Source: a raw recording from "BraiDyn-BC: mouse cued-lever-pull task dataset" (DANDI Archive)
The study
Cortex-wide calcium activity was imaged in mice over 15 sessions of learning to pull a lever with the right forelimb after a tone for water. The same mice were also imaged at rest and, after training, under anaesthesia during sensory stimulation. The collection relates cortical activity to movement and learning.

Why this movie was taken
It is one of the sensory-stimulation recordings, not chosen for what it shows, so it may be uneventful. Head-fixed female VG1-GC#119 (VGluT1-Cre::Ai162, 179 days old) expresses GCaMP6s in excitatory neurons; wide-field imaging through intact skull reports population activity, not single cells. Olfactory bulbs are at top, visual cortex at bottom, left hemisphere on the left (the picture may be rotated or mirrored). Left panel: blue-excited fluorescence, fixed contrast. Right panel: blue minus violet dF/F, brighter = more active, against each pixel's 25th percentile in this clip, -5.9% (black) to +20.7% (white); some blood-flow signal may remain on vessels. Stimuli: flashing light to left eye 3.8-4.8 and 32.3-33.3 s; white noise 13.6-14.6 and 41.7-42.7 s; right whisker pad stimulation 22.1-23.1 and 50.0-51.0 s. The clip is a 0-59.4 s excerpt, 199 frames, about 0.3 s each (9 raw frames averaged), so fast changes are blurred. Motion-corrected by the authors; no bleaching correction. Scale not recorded; no behavioural video.

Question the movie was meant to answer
Does activity across the dorsal cortex change over time under anaesthesia, where, and does any change line up with the light, noise or whisker stimuli?

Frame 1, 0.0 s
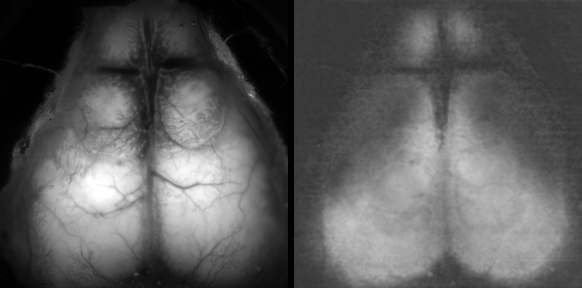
Much of the dorsal cortex is already active before any stimulus, so this is spontaneous activity. Relative to each pixel's own low level, GCaMP6s signal is raised by very roughly 10% across posterior cortex, including visual areas, and along the midline (probably retrosplenial and cingulate cortex). The olfactory bulbs are raised too, while frontal and anterolateral cortex stays near baseline. The near-symmetry suggests that the hemispheres are active together, as callosal and shared thalamic connections would allow. Under anaesthesia, cortical neurons in other studies alternate between synchronous firing (up states) and silence (down states); this may be one such up state, but a single frame cannot show it. Uncorrected bleaching could also lift the earliest frames.

GCaMP6s brightens when calcium enters firing excitatory neurons and decays over about a second, so each pixel pools many cells and their processes. The raw fluorescence instead mainly reflects indicator level, bone clarity and absorption by blood in surface vessels and the midline sinus.

The stimuli test whether sensory input still reaches cortex via thalamus. Crossed pathways predict that left-eye light drives right visual cortex and right whiskers drive left barrel cortex, whereas noise should engage auditory cortex at the lateral edges, which this view may barely include.

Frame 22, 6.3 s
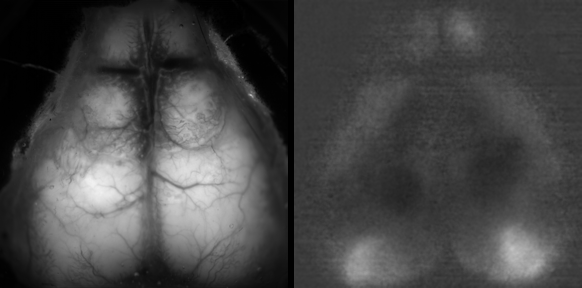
Excitatory populations in both hemispheres rise and fall together, which supports the up/down-state reading. Posterior activity drains by 0.6-0.9 s as a new up state starts anterolaterally. It covers nearly all cortex by 1.5 s, then retreats from the front and builds across parietal and posterior cortex, reaching roughly 20% in places at 3.0 s, before any stimulus. Bleaching cannot explain that rebound, so the earlier concern about it weakens.

The wave is still draining when the left-eye light begins (3.8 s). Right visual cortex turns upward first, from about 5% at 3.9 s to 7% at 4.2 s and 11% at 4.5 s, while left visual cortex stays flat until after 4.2 s. Crossed retinal input through thalamus predicts this lead. Anterolateral populations also restart on both sides at 4.2 s, so the broad wave, near-global at 5.1 s, probably has more than one origin.

By 6.3 s parietal and midline cortex is silent, yet both visual areas hold roughly 9-11%, the right more extensively. The right one has stayed high since the flash, so its circuits probably keep firing for more than a second after the light, longer than GCaMP6s decay should explain. One trial cannot exclude a spontaneous wave; the 32.3 s flash should help.

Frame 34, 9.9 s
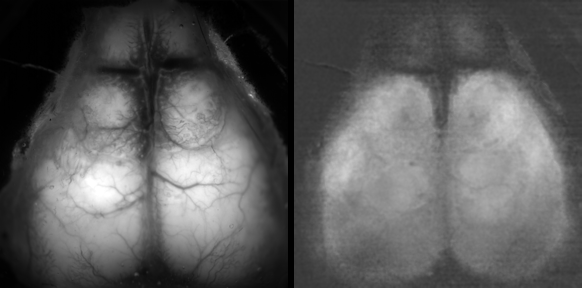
The cortex runs through one complete active-silent cycle and starts another with no stimulus on, so the broad waves are most simply the spontaneous slow oscillation. Frontal and anterolateral populations activate first (6.6-6.9 s) while central cortex is at its quietest. By 7.5 s nearly the whole dorsal cortex is active, and at 8.1 s the front has fallen while midline and posterior cortex stay high. After a lull at 8.7-9.0 s, the front leads again and activity is widespread by 9.9 s, strongest laterally. The two onsets are about 2.4 s apart.

This front-to-back order on both sides suggests that up states spread through recurrent corticocortical excitation, perhaps with thalamic help, and end through adaptation and inhibition, as proposed in other work. GCaMP6s decay probably makes firing look longer than it was.

The paired visual foci outlast the start of the new wave: both are still near 6% at 6.9 s, well above their silent surroundings, and stand out faintly at 7.2 s before the wave absorbs them. Visual and anterolateral networks are therefore active together with silence between them. The foci do not recur before the second wave, which fits a flash-related event. The deep central trough may simply be neuronal silence below the percentile baseline, although blood flow remains possible.

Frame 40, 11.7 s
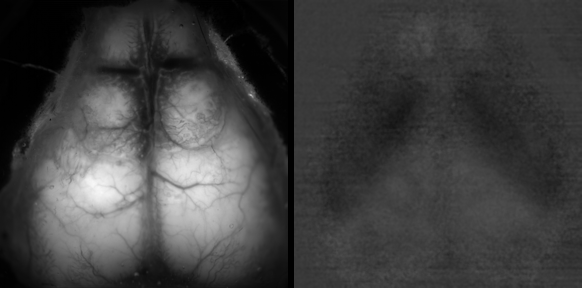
The up state that began at the front now sweeps backward and shuts off in the same order, again with no stimulus on. As frontal and lateral populations decline from 10.2 s, parietal, midline and visual populations are still climbing, and they peak around 10.5 s. By 10.8 s an oblique border on each side separates quieting anterolateral cortex, probably including somatosensory areas, from still-active posteromedial cortex. Posterior signal then drains without spreading further, and nearly all cortex is quiet by 11.7 s.

This order suggests that each region stays active for a similar time before adaptation, inhibition or lost recurrent drive silences it. The mirrored borders point to bilateral coordination and possibly to networks with different excitability. Part of the slow fade is GCaMP6s decay.

The anterolateral trough deepens after activity ends there, as expected for a down state, although a delayed blood-volume rise could add to it. Both olfactory bulbs dim as the cortex quiets, from about 3-4% to 1%, so they may share some of the drive that sets cortical activity.

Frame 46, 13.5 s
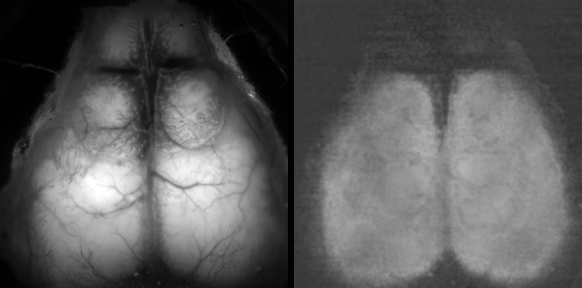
The cortex passes through a near-global down state and then launches another up state that covers nearly the whole dorsal surface, before the noise starts at 13.6 s. Silence spreads backward from anterolateral to medial frontal and posterior cortex by 12.3 s, when anterolateral populations are already beginning to recover, faintly and more clearly on the right. By 12.6 s they form paired active bands while visual areas remain at their lowest. Activity reaches most cortex by 12.9 s, with posterior patches lagging, and nearly all of it by 13.5 s, at roughly 10%.

The regions silenced first restart first, probably because they have had longest to recover from adaptation. The moving trough, reversed within a few tenths of a second, favours neuronal silence over slow blood-volume change. The olfactory bulbs sink to baseline with the cortex by about 12.6 s and turn up slightly as it reactivates, so here they follow it weakly and a little late.

Onset intervals of about 2.4 and then 3 s suggest a loose intrinsic rhythm. The noise will therefore meet an already active cortex, so a broad rise alone cannot be credited to sound.

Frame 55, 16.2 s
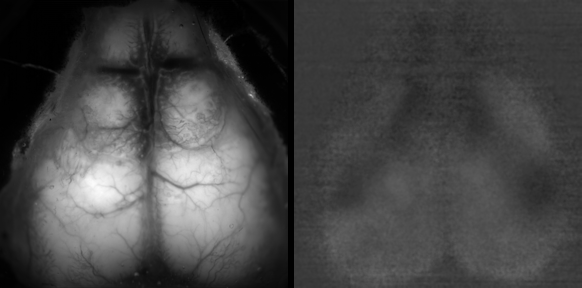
The cortex passes through two up states around the noise (13.6-14.6 s), without a clear sound-specific response. The first peaks near-globally at 13.8 s. Lateral and anterolateral populations then keep climbing to about 10-13% by 14.4 s while posterior and midline populations quiet, and by 15.0 s activity again covers most cortex. The two peaks are only 1.5 s apart, closer than the earlier waves, so noise may have hastened the second. The lateral surge starts within about half a second of sound onset, a plausible time for an evoked response, but it is strongest in the same anterolateral bands that begin spontaneous waves and is not centred on the posterolateral edge where auditory cortex should lie. The 41.7 s noise is a better test.

The wave ends unevenly. By 15.3 s lateral patches, probably somatosensory, and medial frontal patches are falling silent, while paired parietal foci (perhaps limb or trunk somatosensory cortex) and posterior cortex stay active. Silence thus seems to begin at several sites, beyond one backward-moving border, perhaps reflecting local differences in adaptation or inhibition. By 16.2 s most cortex is quiet; the faint right anterolateral signal could be residual or a new onset.

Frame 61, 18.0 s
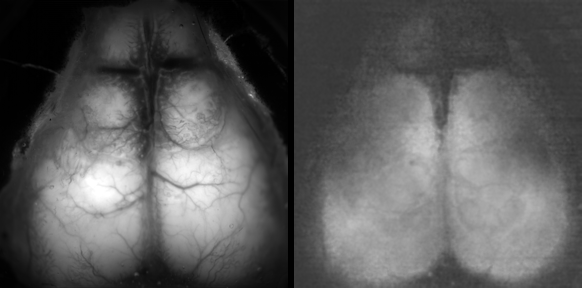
The cortex falls into a global down state and then starts an up state from a different place, with no stimulus on. By 16.8 s nearly all populations are silent, including the faint right anterolateral signal, so that was more likely residual or an abortive onset than the start of this wave. At 17.1 s excitatory neurons along the midline (probably cingulate and medial motor cortex, stronger on the left) and in posterior cortex become active together, while anterolateral cortex stays at its lowest. Activity then builds for about 0.9 s to roughly 10-15%, filling frontal and parietal cortex; lateral somatosensory areas lag even at 18.0 s.

This corrects my earlier suggestion that the first regions silenced restart first: lateral cortex quieted early but recovers last. Up states can evidently begin in different networks. Near-simultaneous medial and posterior onset probably reflects their long-range connections or shared thalamic drive, although 0.3 s averaging could hide rapid spread. The noise ended 2.5 s earlier, making a direct auditory response unlikely.

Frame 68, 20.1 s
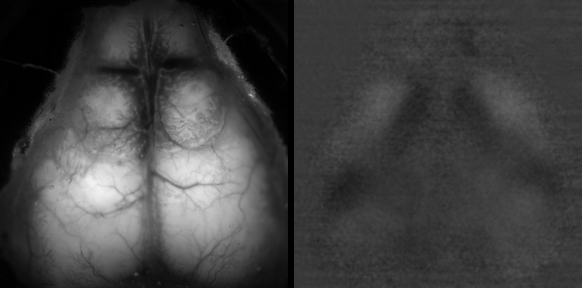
The up state that began along the midline ends front to back, while anterolateral networks start a separate, local event with no stimulus on. Medial, parietal and posterior populations keep climbing to a peak around 18.6 s, roughly 15%, as anterolateral cortex falls silent across mirrored oblique borders. That corrects my last note: lateral somatosensory areas were not simply late, because they never fully joined this wave.

Anterolateral populations then reactivate from 19.2 s, while posterior cortex is still draining. They form paired bands, probably in lateral sensorimotor cortex, that are clearest at 19.8 s and fading by 20.1 s without spreading. A dark trough separates them from posteromedial cortex, so neighbours that have just fired are probably too adapted or inhibited to be recruited.

Different networks can therefore occupy opposite states, yet the left and right bands stay paired, suggesting callosal or shared subcortical coupling. Similar bands without sound further weaken a noise-specific reading at 14.4 s.

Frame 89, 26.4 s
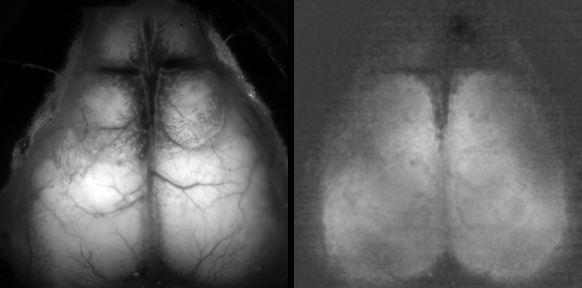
The cortex cycles from local activity through a weak up state, a deep global silence and a stronger up state, and right-whisker stimulation (22.1-23.1 s) probably adds a response in left posterolateral cortex. A left parietal focus stands out at 21.0 s; posteromedial and visual cortex join by 21.3-21.6 s, and the wave peaks at 21.9 s, averaging only about 5%, before the stimulus. It is therefore spontaneous.

While that wave subsides, left posterolateral populations climb again, from about 5% at 22.2 s to 7-8% at 22.5-22.8 s, whereas the mirror site on the right stays near 4%. Neighbouring left posterior cortex also rises at 22.8 s. The excess fades by 23.7 s. Crossed trigeminal input through thalamus predicts this side and timing, and the position suits posterior barrel cortex. The same left bias follows both whisker stimuli in another recording of this animal.

By 24.3 s nearly all populations are silent. Paired anterolateral bands reactivate from 24.9 s while posterior cortex is still silent; right lateral somatosensory cortex is slow to join. By 26.4 s activity is near-global, about twice the 22.2 s level, so deep silence may have let adaptation recover. The olfactory bulbs are also lowest around 24.6-25.2 s, then begin to rise.

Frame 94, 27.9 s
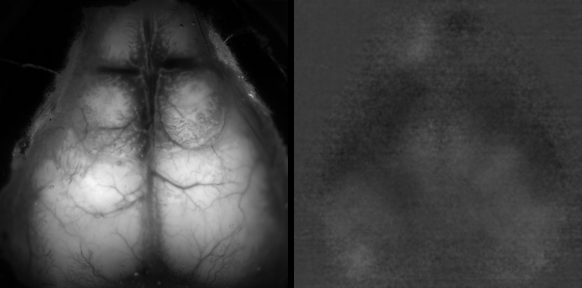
The up state peaks at 26.7 s, roughly 14% near the midline, then shuts down across both hemispheres within about 1.2 s, with no stimulus on. Frontal and anterolateral populations fall first, medial and posterolateral ones later, repeating the front-to-back ending of earlier waves. Because GCaMP6s itself decays over about a second, so quick a fall suggests that most neurons stopped firing nearly together, probably soon after the peak. Anterolateral cortex stays at only about 5% on both sides even at the peak, slightly weaker on the left, so it was incompletely recruited in this wave although it started it.

A small left posterior focus, probably visual cortex, outlasts its surroundings from 27.3 to 27.9 s, exceeding them by only 2-3%. Lingering one-sided visual activity can therefore occur without light, but it is smaller than the paired foci at 6.3 s and only slightly weakens a flash-related reading of them.

Both olfactory bulbs brighten with the cortex from about 25 s, each by 5-6%, peak at 27.0 s and dim again. The right only looks dark because it started lower. The bulbs thus rise together and trail the cortex slightly, through shared drive, breathing or blood flow.

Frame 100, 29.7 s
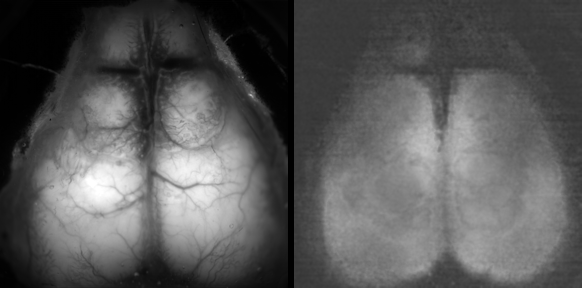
The cortex passes through a deep global down state and launches another up state from the front, still before the 32.3 s flash. The left posterior focus dies out by 28.2 s. Paired frontal-anterolateral populations then activate at 28.5 s, about 3.6 s after similar bands at 24.9 s, consistent with the loose rhythm. At 28.8 s they strengthen while visual areas are at their lowest. By 29.4 s activity is near-global, so recruitment took roughly 0.9 s, as expected for excitation relayed between neighbouring and long-range networks.

The spread is uneven: at 29.1 s frontal, medial and lateral populations are active around two mirrored, round parietal patches (perhaps limb or trunk somatosensory cortex) that stay quiet, the left one longest. These parietal areas were among the most active at 3.0 s, so their circuits can fire strongly; here they are recruited late, perhaps because of stronger inhibition or slower recovery. By 29.7 s medial cortex is strongest, roughly 12%, while anterolateral cortex already dims.

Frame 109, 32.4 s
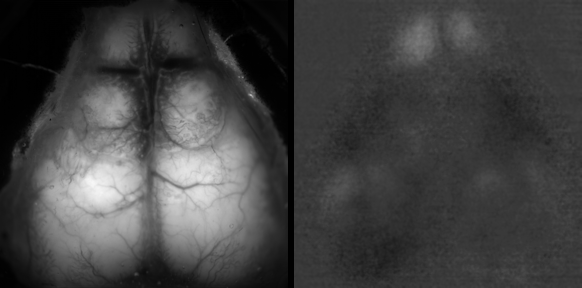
The cortex prolongs this up state with a second, regional surge, then falls silent just as the left-eye light begins (32.3 s). By 30.6 s posterior populations, including visual and probably retrosplenial cortex, have quieted while medial frontal and lateral populations strengthen on both sides. This differs from the usual front-to-back ending. At 31.2 s parietal cortex is strongly active and posterior cortex partly recovers, while anterolateral cortex dims, so excitation probably re-entered posterior networks before the whole cortex had reached a down state.

Activity then collapses within about 1.2 s. Small paired parietal and lateral foci are the last to fade; the parietal patches that joined late at 29.1 s thus also stop late, as if their cycle is delayed.

Both olfactory bulbs brighten during the up state from about 29.4 s, peak near 31.2 s with the cortex, and fade more slowly than it, so they still stand out in the silent cortex. They appear to follow the cortical cycle with a slower time course, on top of a level of their own.

At 32.4 s right visual cortex shows no clear response and left is especially low. The light therefore meets a quiet cortex, a cleaner test than the first flash.

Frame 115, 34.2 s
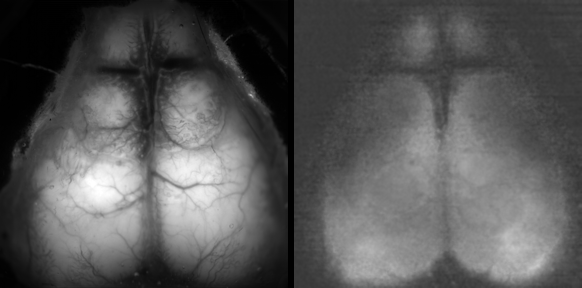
The left-eye light probably triggers this up state: it is the clearest stimulus-aligned response so far. Right visual cortex activates first, faintly at 32.7 s, about 0.4 s after light onset, as crossed retinal input via thalamus predicts. Left visual cortex joins at 33.0 s, perhaps through callosal connections, uncrossed fibres or light reaching the other eye, and briefly matches the right.

From 33.3 s midline populations, probably retrosplenial and cingulate, switch on, and by 33.6 s activity fills parietal cortex. Frontal cortex follows by 34.2 s, while anterolateral cortex recovers last and weakly. This back-to-front order reverses most earlier waves, suggesting that sensory drive ignited visual circuits and recurrent excitation recruited the rest. In other work, light is indeed enough to trigger cortical bursts under isoflurane [PMC7835516]. Right visual cortex is strongest at 34.2 s, roughly 12-13%.

A spontaneous wave was also nearly due, so one trial cannot prove causation. Still, the right-first onset matches the right visual lead at 4.2 s, and both flashes in another recording of this animal produce it too.

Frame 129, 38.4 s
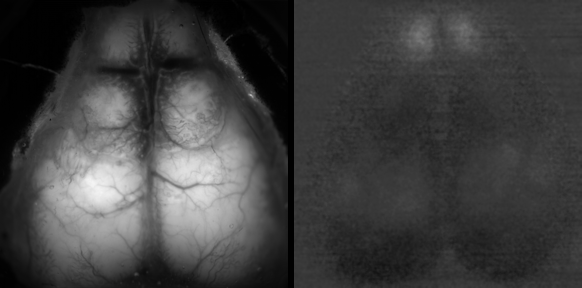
After the flash, visual networks keep firing and strengthen again, and then the whole cortex runs a stronger up state in the back-to-front direction. By 34.8 s parietal and anterolateral populations have quieted, but paired visual foci brighten. The right one, larger, barely falls after the flash and climbs to about 15% at 35.1 s; the left dips to about 9% at 34.5 s before rising again, so this is sustained and renewed firing and not just GCaMP6s decay. The foci appear 1-2 s after light offset, as at 6.3 s. Similar late foci follow both flashes in another recording of this animal and in a second animal, so they are very probably flash-related. In awake mice, visual neurons give a delayed response hundreds of milliseconds after a flash that lasts about 2 s [PMC4537103]; reverberation in cortical or thalamocortical loops, or an off response, could produce it here.

By 35.7 s medial, parietal and posterior cortex are active behind mirrored anterolateral borders, reaching nearly 20% in places at 36.3 s. Anterolateral populations join by 36.9 s as posterior ones decline, and lateral cortex fades late, reversing the usual ending. This large wave followed only partial silence, which weakens my idea that deep silence sets wave strength. Cortex is silent by 38.4 s, lowest in visual areas, while the bulbs dim more slowly.

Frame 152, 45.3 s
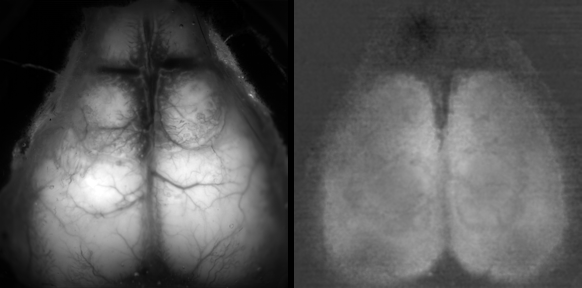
The cortex runs a full down-up-down-up cycle, and the noise (41.7-42.7 s) does not visibly trigger an up state. Paired parietal foci are the last to fade, near 39 s. After deep silence at 39.6 s, anterolateral bands restart from 39.9 s and activity covers both hemispheres by 40.8 s, before the sound, averaging about 6% and reaching 10% near the midline. That wave has largely collapsed by 42.0 s, early in the noise. A faint left lateral focus is already present at 41.1-41.4 s, before the sound, and declines steadily through it, so it is residual activity and not an auditory response. This second trial weakens my suggestion that the first noise hastened a wave, although networks that have just fired may be refractory.

Silence deepens after the noise. At 44.1 s paired anterolateral bands reactivate while posteromedial cortex is at its lowest, and activity is near-global by 45.3 s, repeating the 24.9-26.4 s sequence. Blood-volume change or bleaching may exaggerate the trough.

Both olfactory bulbs sink below baseline in the silence and turn upward from about 45.0 s, just after the cortex; the left remains the lower of the two.

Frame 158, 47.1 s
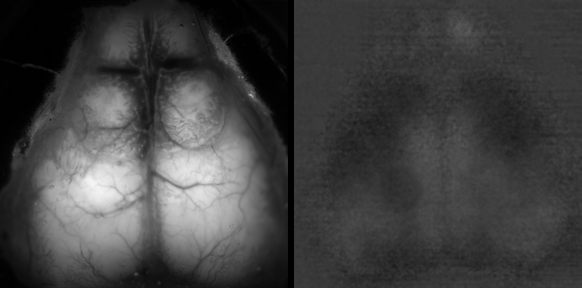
The cortex completes this up state and shuts it down within about 1.2 s, with no stimulus on. Firing peaks across both hemispheres around 45.6-45.9 s. It is strongest, roughly 15%, in populations beside the midline (probably cingulate and medial motor cortex), which may act as a hub through their long-range connections.

Anterolateral populations fall first, behind mirrored oblique borders by 46.2-46.5 s. Medial and posterolateral networks outlast them, much as at 26.7-27.9 s, while the most posterior cortex also darkens by 46.8 s, so silence closes in from more than one side. GCaMP6s decay probably supplies part of the residual signal.

The round left parietal patch is weaker than its right counterpart and drops below its surroundings by 46.8 s. This corrects my idea that the parietal patches have a fixed delay: here the left one quiets early.

Both olfactory bulbs brighten with this up state and peak near 46.2 s, about 0.3 s after the cortex. The left rises about as much as the right but from a lower level, so it ends only near baseline.

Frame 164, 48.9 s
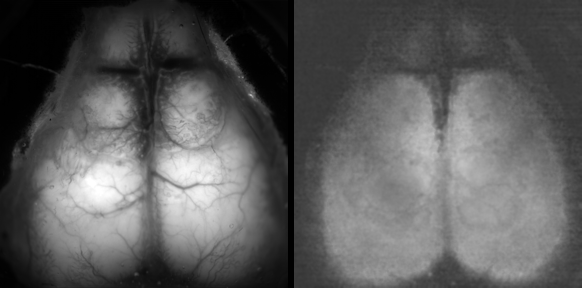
The cortex passes through a brief global down state and restarts from two separate places at once, with no stimulus on. Anterolateral populations, which quieted first, are already returning to baseline by 47.7 s while parietal and medial frontal cortex is at its lowest. By 48.0 s they form paired bands, and a second pair of foci lights up in posteromedial cortex, probably retrosplenial or medial visual areas. Tissue between them is still silent, so this is not one wave passing across the surface; long-range connections or shared thalamic drive probably couple the sites. In other work, bursts under isoflurane also begin at shifting cortical sites that thalamic activity helps to set [PMC7835516]. Recruitment then fills most cortex by 48.6 s and reaches roughly 11-13% beside the midline by 48.9 s.

The left parietal patch, which quieted early, is the last and weakest to join. It fired strongly in earlier waves, so this more likely reflects stronger inhibition or slow recovery at this moment than a fixed low excitability. It lies where raw fluorescence is brightest, so an optical bias is possible.

Both bulbs dip around 48.3 s and rise again as the cortex activates. The 50.0 s whisker stimulus will probably meet an active or adapting cortex, limiting that test.

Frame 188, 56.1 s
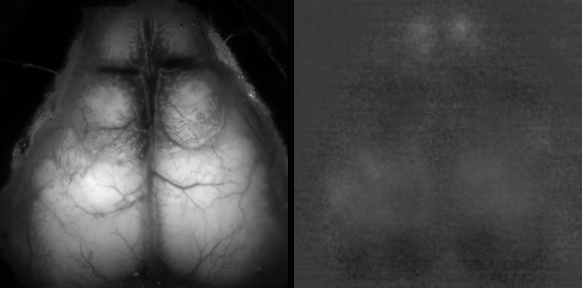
The right-whisker stimulus (50.0-51.0 s) probably engages left somatosensory cortex, though it meets a wave that is already biased to that side. Left posterolateral populations exceed the right ones before the stimulus (about 16% against 12% at 49.5 s). As frontal and anterolateral populations silence from 50.1 s, the right side falls quickly while the left holds a focus, 11% against 5% at 50.4 s and 8% against 3% at 50.7 s. Crossed whisker input predicts this, the focus lies where the left rise followed the 22.1 s stimulus, and another recording of this animal shows the same bias. A contralateral response is therefore likely, although uneven decay could supply part of it here, and sound from the stimulator remains possible.

A new wave starts frontally and laterally from 50.7-51.0 s, and by 51.3 s these areas are active on both sides around two quiet parietal patches, the left quieter. Activity covers most cortex at 52.5 s and reaches nearly 20% in frontal and lateral areas at 53.7 s. Around 54.3-54.9 s those same patches are among the most active regions, exceeding 20% in places, while the front and posteromedial cortex fade. Their circuits thus fire strongly, but late. By 56.1 s cortex is silent, while both bulbs fade more slowly.

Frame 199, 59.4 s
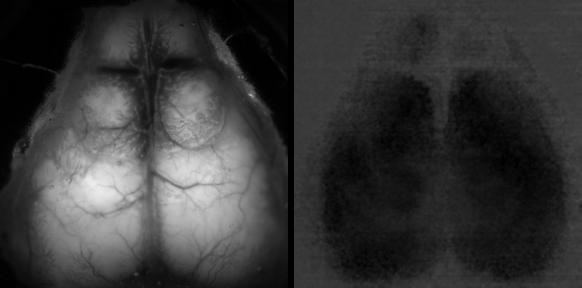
The cortex fires one last brief, spontaneous up state and drops into a deep down state, more than five seconds after the whisker stimulus. Residual parietal activity is gone by 56.7 s, when visual areas are lowest. At 57.0 s populations along the left side of the midline, probably cingulate and retrosplenial, switch on first, with the right still nearly silent. Within about 0.3 s excitatory neurons across both hemispheres join, while a left posterolateral patch, probably lateral visual cortex, lags. An up state can thus begin on one side and recruit the other almost at once, probably through callosal connections or shared thalamic drive.

Activity peaks near 57.6 s at only about 5% on average and under 10% anywhere. Lateral and medial frontal populations dim by 58.2 s, and parietal, medial and posterior cortex follow by 58.8 s. The parietal patches join without obvious delay, so my description of them as late-firing applies only to some waves.

By 59.4 s cortex lies several percent below baseline; neuronal silence probably dominates, but bleaching or blood-volume change may deepen it. The left bulb dims more than the right. Overall, spontaneous up and down states dominate: the second flash gives the clearest stimulus-aligned response, both whisker stimuli give a weaker left-sided one, and noise evidence is unconvincing.

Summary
Under anaesthesia, excitatory neurons across the dorsal cortex alternate between shared activity (up states) and near-silence (down states). Recurrent corticocortical excitation, probably with thalamic help, would spread each up state, and adaptation or inhibition would end it. GCaMP6s reports this as waves averaging 5-14%, up to about 20% locally, mostly 2-5 s apart and largely paired across hemispheres.

Cortex was already active at 0.0 s. Activity started frontally and anterolaterally at 6.6-6.9 and 9.0-9.3 s, and cortex was nearly silent at 11.7 s. Later waves began anterolaterally (12.3 s), along the midline and posteriorly (17.1 s), at separate sites (48.0 s) or beside the left midline (57.0 s). Many ended front to back, leaving posterior signal last (16.2 and 27.9 s). After the second flash, activity spread from visual cortex forward (32.7-34.2 s), and a stronger wave near 36 s also advanced forward. Near-global activity returned at 45.3 s. A last brief wave peaked near 57.6 s, and cortex was deeply silent at 59.4 s.

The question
The movie answers this partly. Activity clearly changes across nearly all dorsal cortex: compare 45.3 s (active) with 27.9 and 59.4 s (quiet). Most changes occur without a stimulus. The best alignment is with left-eye light. At the second flash, right visual cortex activates at 32.7 s, then left at 33.0 s, from a quiet cortex; at the first, right visual cortex also rises first (4.2 s), within a broader wave. Another recording of this animal shows the same right-first order. Right-whisker stimulation is followed by a left posterolateral excess, probably barrel cortex, both times (22.5-23.4 and 50.4-50.7 s). It is weaker and overlaps ongoing waves, and the second excess began before the stimulus, but the same left bias recurs in another recording of this animal. Noise gives no convincing response (13.8-14.4 and 42.0 s), though auditory cortex is barely in view. Two trials per stimulus cannot by themselves exclude coincidence.

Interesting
1. Visual cortex holds paired foci, larger on the right, that outlast each flash by 1-2 s and stand out as the rest of cortex quiets (6.3 and 34.8 s). The first is a continuation of firing since the flash; the second strengthens again. Reverberation, a thalamocortical rebound or an off response could explain this; a delayed visual response lasting about 2 s is known from awake mice [PMC4537103]. That the foci are flash-related is fairly certain, because they recur after flashes in another recording of this animal and in a second animal; the mechanism is open. Flashes of varied duration, with thalamic recordings, would test it.

2. Up states start in different networks and travel in different directions, and the flash may have reversed the usual order. Sensory input might select where a wave begins. The varied origins are fairly certain and match shifting onset sites under isoflurane in other work [PMC7835516]; the flash effect is tentative. Flashes timed to down states, compared with sham times, or focal optogenetic stimulation would test it.

3. The two olfactory bulbs mostly brighten and dim together, trailing the cortex by about 0.3-0.6 s (peaks at 27.0 and 46.2 s), on top of slower drifts that differ between them. Shared ascending drive, breathing, blood flow or some light scattered from frontal cortex could each contribute. The coupling is moderately certain here, its cause speculative; in another recording of this animal the bulbs stay bright over silent cortex, so they also have activity of their own. Recording respiration and blocking one nostril would test it.

